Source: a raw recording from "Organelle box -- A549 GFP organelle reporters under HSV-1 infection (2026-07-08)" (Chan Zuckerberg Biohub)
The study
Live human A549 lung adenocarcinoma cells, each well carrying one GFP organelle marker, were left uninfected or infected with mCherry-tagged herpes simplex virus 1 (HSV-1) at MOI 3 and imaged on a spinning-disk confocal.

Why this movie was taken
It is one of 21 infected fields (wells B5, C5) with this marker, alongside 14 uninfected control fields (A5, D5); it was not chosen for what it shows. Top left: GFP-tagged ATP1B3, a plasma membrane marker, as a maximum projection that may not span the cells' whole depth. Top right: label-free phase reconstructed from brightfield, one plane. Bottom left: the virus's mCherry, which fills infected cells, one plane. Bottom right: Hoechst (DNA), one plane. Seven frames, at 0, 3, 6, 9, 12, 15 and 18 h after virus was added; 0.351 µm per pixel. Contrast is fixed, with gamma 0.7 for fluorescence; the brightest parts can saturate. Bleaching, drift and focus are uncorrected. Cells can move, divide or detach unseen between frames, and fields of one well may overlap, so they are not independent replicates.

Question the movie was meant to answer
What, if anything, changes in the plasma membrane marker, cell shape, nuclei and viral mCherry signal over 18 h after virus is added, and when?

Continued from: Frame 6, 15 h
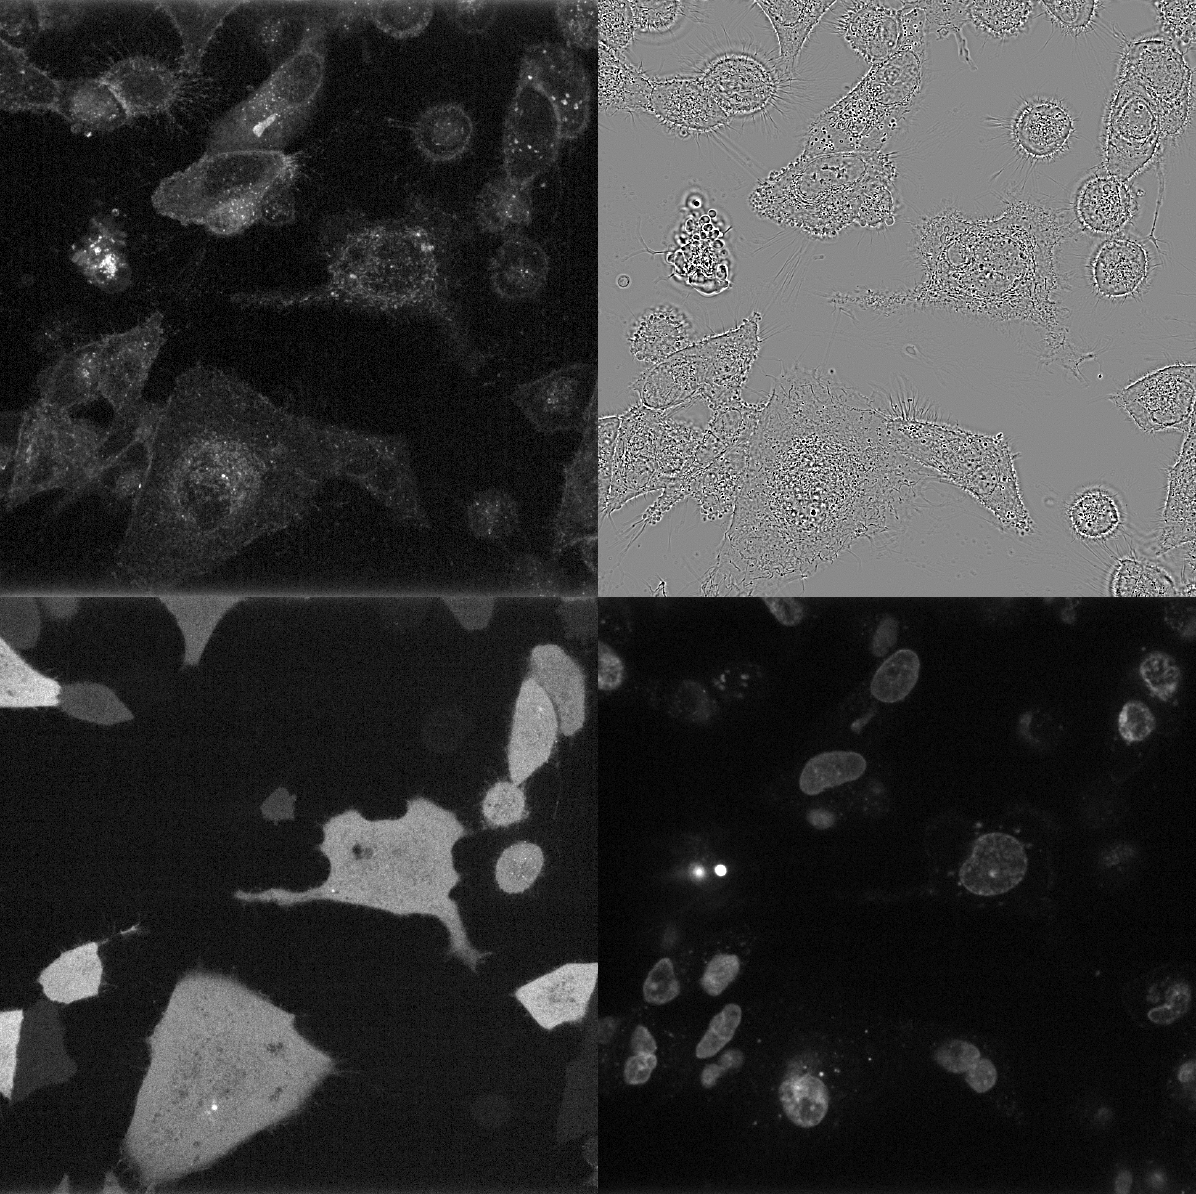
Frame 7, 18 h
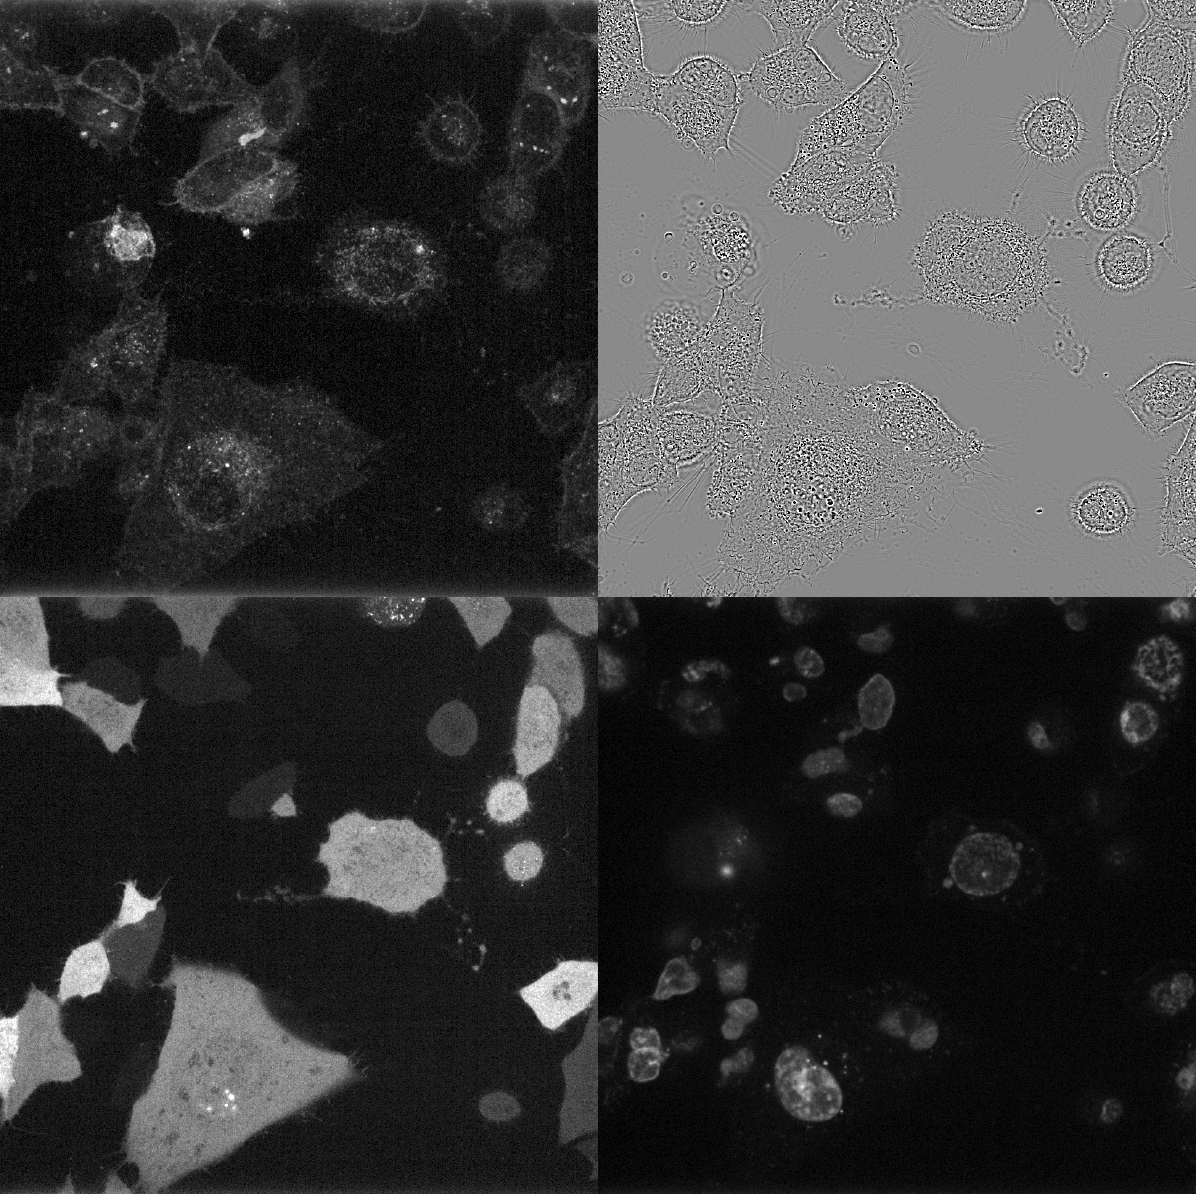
The two earliest infected cells are diverging, while viral gene expression reaches later cells: about thirty now carry mCherry, over a third of the field. The central cell has drawn its body into a compact oval, from about 1,700 to 1,200 µm², leaving its tails as beaded, mCherry-containing fragments, probably because adhesions held while the thinned tails broke up. Its nucleus, now about 470 µm², keeps a thin chromatin rim around granular Hoechst, encircled by ATP1B3 puncta. The first cell stays spread over about 3,300 µm² with little reporter gain, but the bright mCherry puncta over its nucleus have multiplied, perhaps as intranuclear aggregates or viral assemblies, and its nucleus appears larger, with coarser chromatin; part of that may be its return to focus. The upper-right nuclei remain strongly reticulated.

The spiky rounded cell and the lower-right one are now plainly mCherry-positive, supporting rounding before strong reporter. At upper left, clumped DNA persists in the same cell, now weakly but clearly positive and pressed against its neighbour, so viral chromatin disruption rivals a stalled mitosis. One of the apoptotic remnant's two DNA balls is no longer seen, its ATP1B3 mass remains compact and it is still mCherry-negative. A few spread cells also lack reporter, so infection remains asynchronous.

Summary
HSV-1 expresses its genes in the nucleus while reshaping host chromatin, adhesion and membrane traffic; these A549 cells went through this asynchronously. At 0-3 h they were spread, motile and dividing, with ATP1B3 on their surfaces and in perinuclear pools, and no viral mCherry. One large cell had retracted by 3 h and clearly expressed mCherry by 6 h. Counting faint cells, about a dozen were positive at 9 h, fifteen at 12 h, two dozen at 15 h and thirty at 18 h. The sheet retracted from 6 h, its cover falling from 91% to 46% of the field.

In the central cell, the nucleus swelled by 9 h (about 230 to 340, later 470 µm² in section) and Hoechst retreated to its rim, probably as replication compartments grew. Its ATP1B3 gathered into a perinuclear mesh at 9 h, then broke into puncta from 12 h. Its margin drew in at 15 h, leaving a compact body and beaded tail remnants at 18 h. The first positive cell instead retracted, respread and stayed flat. Other cells rounded from 9 h, and one mCherry-negative cell underwent apoptosis-like fragmentation by 12 h.

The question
The movie answers much of it when set beside two uninfected fields (wells A5, D5). Viral mCherry is absent at 0-3 h, detectable at 6 h, then spreads and brightens unevenly through 18 h; uninfected cells never show it. ATP1B3 is lost as well as moved: its signal per covered area falls by about two thirds over 18 h, against 20-34% in the uninfected fields, so bleaching explains only part. The loss exceeds the controls by 6 h, before most cells show reporter, and is deepest in mCherry-positive areas. Host shutoff (PMC7925104), altered traffic and spreading or focus could contribute; the movie does not separate them. What remains shifts toward perinuclear mesh or puncta in some infected cells at 9-18 h. Cell shape diverges from 6 h: uninfected sheets close to 97-99% cover while this one opens. Retraction at 3 h is not clearly viral, since uninfected cells can carry the same fringes. Chromatin is displaced in the central cell and gapped in the upper-right pair by 9 h, and coarser in the first cell at 15-18 h; emptied, rimmed nuclei recur in another infected field but were not seen in the controls. Segmented nuclei stay near 26-31 here but rise by more than half in the controls, suggesting that net growth stops. Single deaths cannot be assigned to virus.

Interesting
1. Reporter level and cell damage are uncoupled. At 9 h the first cell had more mCherry than the central cell, but only the latter had emptied chromatin; by 12 h the central cell had overtaken it, and later cells outshone both. Replication stage may differ from reporter output. The difference is clear, its cause uncertain. ICP8 imaging with single-cell viral RNA and genome counts could test this.

2. The central nucleus was almost empty of Hoechst at 9 h, yet held faint granular signal from 12 h. Viral DNA may have accumulated, or host chromatin returned; a different focal plane is also possible, so confidence is low. Z-stacks with EdC-labelled viral DNA and a histone marker would separate these.

3. The central cell's tails outlasted its retraction and broke into mCherry-containing beads by 18 h. Persistent adhesions probably held them; what the beads carry is unknown. The fragmentation is clear, its mechanism uncertain. Minute-scale imaging with paxillin and capsid markers, and myosin inhibition, could test both.

